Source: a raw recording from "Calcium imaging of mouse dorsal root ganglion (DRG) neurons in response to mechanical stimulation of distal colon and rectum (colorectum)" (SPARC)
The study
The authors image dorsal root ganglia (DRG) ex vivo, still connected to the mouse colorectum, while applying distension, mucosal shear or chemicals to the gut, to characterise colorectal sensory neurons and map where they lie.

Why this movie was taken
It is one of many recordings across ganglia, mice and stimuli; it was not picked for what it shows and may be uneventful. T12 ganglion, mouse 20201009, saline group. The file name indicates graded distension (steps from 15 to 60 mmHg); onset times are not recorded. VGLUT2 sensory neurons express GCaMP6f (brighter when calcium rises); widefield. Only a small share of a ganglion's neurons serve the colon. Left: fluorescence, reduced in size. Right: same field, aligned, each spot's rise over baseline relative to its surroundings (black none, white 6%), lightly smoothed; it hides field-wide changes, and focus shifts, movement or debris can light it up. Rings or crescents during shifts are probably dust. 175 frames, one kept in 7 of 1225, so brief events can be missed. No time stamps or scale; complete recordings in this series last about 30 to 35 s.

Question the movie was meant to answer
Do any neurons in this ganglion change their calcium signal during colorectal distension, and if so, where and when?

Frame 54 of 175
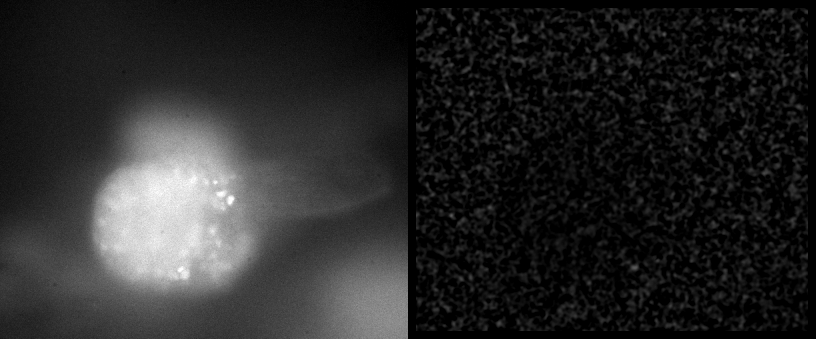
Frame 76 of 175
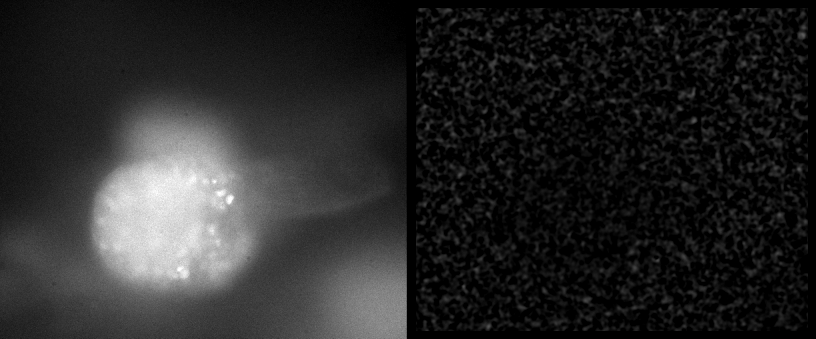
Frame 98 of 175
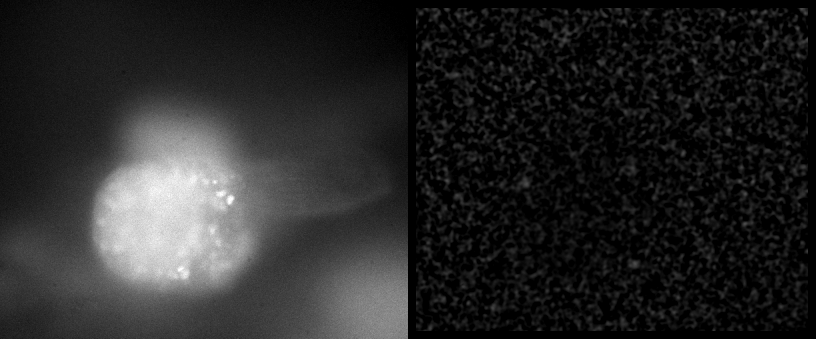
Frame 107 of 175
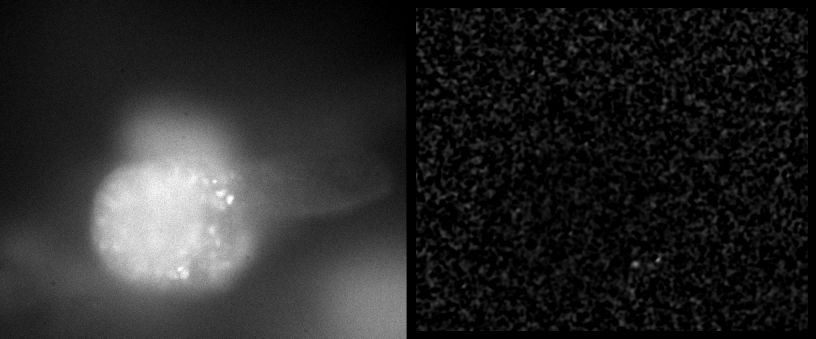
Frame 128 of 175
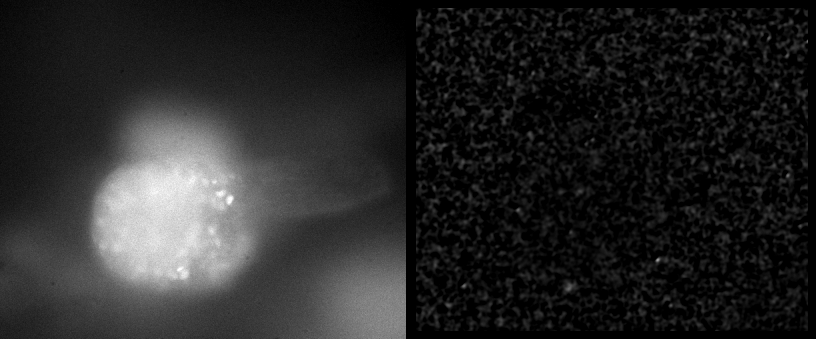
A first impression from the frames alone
Some neuron rises or peaks shortly after each of the four returns of the ganglion: possible off-responses to gut emptying. By the notes' timing, the tissue returns at frames 33, 65, 98 and 131. A weak interior soma begins to rise near 37, the lower-margin neuron peaks at 69-70 and has a small peak at 100, and the interior neuron rises again from 135. That is 2-5 kept frames after each return, or about 0.4-1 s if the recording lasts about 33 s. The summary treats two of these as lags of an on-response. Inference: unloading, or a contraction rebounding onto an emptying gut, could itself excite some afferents. The cells differ, two were already active before the return, and I found the alignment after the fact, so chance is a real rival.

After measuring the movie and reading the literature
Nerve-cell flickers after gut emptying look like chance
Different nerve cells in a mouse ganglion brighten faintly around the moments when the stretched gut is probably released, but only 3 of 24 cell-and-release pairs stand out (about 2.4 expected by chance), and none of 22 cells in four recordings does it at three or more of the four releases.

First, what could not be done: there is no pressure log, full-rate trace or repeat of the same step, so release itself is inferred and any cause is untested.

The first reader noticed that some neuron seems to brighten shortly after each of the four times the ganglion springs back, and suggested that colorectal afferents might fire when the gut empties.

The timing is sound. Registration shows returns near frames 33, 65, 98 and 131, and the companion recording at another depth shows the same schedule more cleanly. The published protocol is four 5-second pressure steps; 25 kept frames is 5 s at 35 raw frames per second. The returns are thus very probably pressure releases.

The neural part is weaker. Of the three named cells only one, the weak interior soma, begins a rise after the return assigned to it. The lower-margin neuron was already about 2% up and merely crests four to five frames later. The interior neuron had been active since frame 103, dips at 131-133 and recovers. GCaMP6f in these neurons takes 1-2 s to recover, so a crest within a second of release needs no off-firing.

Chance is not rejected. Three of 24 cell-return pairs stand out where 2.4 are expected, and no cell does so at three returns. With all six cells, 39% of random shifts hit all four returns. Results that lean the other way: dropping one rhythmic cell lowers that to 10% (count p = 0.17), and the three named cells alone, chosen after the fact, give p = 0.076. Sham regions show no step at returns, so general movement is not the source, and averaging or frame-skipping cannot make rises seconds long.

The other three scored distension movies do not rescue the idea: 12 of 88 pairs in all four movies against 8.8 expected, and 0 of 22 cells at three or more returns; pooled p = 0.18. Single movies reach 0.049 (mouse 0312) and 0.021 (0616, one of two nulls), driven by isolated events. The best candidate, in the companion recording, rises at two of four returns and falls at a third. Moving the assumed returns three frames earlier gives a stronger excess (p = 0.001-0.019), which suggests rises that begin late in a step rather than at release; that too was found after the fact.

Power is low: one small transient per return in a random cell is found in only a quarter of runs, a population-wide effect in 92%. A rare, unreliable off-response is not excluded.

The nearest paper, PMC7991386, classes neurons by responses to the steps and has no match for off responses; its figures could not be viewed. I judge the pattern mainly coincidence, with slow decay of step-evoked activity contributing.

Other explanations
1. True off-response of a rare afferent (unloading or rebound contraction): about 10%. For: Lyr2 cell 189,172 steps +1.9% and +3.0% at 2 of 4 returns (65, 130); 0312 cell 94,291 +3.2% at 1 of 4; 197,185 once clearly; named-cell count p=0.076; 0616 p=0.021 (independent shifts); 0312 p=0.049 (common shift). Against: 0 of 22 cells at three or more returns; the Lyr2 cell falls 1.4% at 97 and begins climbing before 65; the 0312 cell turns up at about 49-50, at or before its return; pooled p=0.18.
2. Late on-response with slow GCaMP decay: about 15% as main cause. For: moving the assumed returns 3 frames EARLIER gives a pooled excess (p=0.001-0.019 over four window choices, uncorrected), whereas moving them later mostly does not (p=0.048-0.47; the 0.048 is at +3 frames in the widest window). Rises thus tend to start late in a step, before release. Found after the fact.
3. Motion or focus artefact: about 5%. 238 sham ROIs show mean steps of -0.01 to +0.03% at returns, so motion does not produce rises in general; the 131-133 dip coincides with movement and could be partly optical. Dark specks such as 260,250 that brighten during steps are dust.

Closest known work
Nearest opened: PMC7991386: same preparation and stimulus; neurons classed by responses to the steps; no text on release; warns that movement gives false signals. What would be left as new, firing on release, is not established here. PMC6513768 (opened): same group, L5-S1, same four classes; GCaMP6f returns to baseline in 1-2 s, so a crest about 1 s after a step can be residual calcium. PMC3791392 (opened at search words): stretch-activated calcium in mouse colonic spinal afferent endings; no unloading response in the passages returned. PMC6288476 (opened at search words): review; muscular afferents respond to stretch and to contraction, so a rebound-contraction route is plausible; its reference list names Blackshaw 1987 on vagal discharge during contraction and relaxation (title only). PMC4652643 not available. PMC11017743 (not opened, abstract only): spontaneous calcium transients imaged in mouse L4 DRG in vivo, an ordinary precedent for unevoked flicker.

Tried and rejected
Phase correlation alone (replaced by iterative least-squares registration). Right panel used only to find spots: it is smoothed in time and space, which can move an apparent onset a frame or so; measurements come from the aligned left panel. Keeping 1 frame in 7 (0.2 s) and size reduction cannot create a rise seconds long but blur its latency and hide brief spikes. Saturated cell 198,231 excluded; speck 260,250 rejected as dust. Portrait movies first mis-split (panels are stacked), redone for three. 0321 T12 rejected for movement. Step times for 0312 and 0616 read from motion plus the 25/8 schedule, partly assumed for 0616; shifting all return times by up to 3 frames changes the pooled result only in the sense given under rival 2. The same test at step onsets shows no excess either (pooled p=0.48), so it is no positive control; implants were used. Cells were chosen by activity, which is not independent of the effect sought.

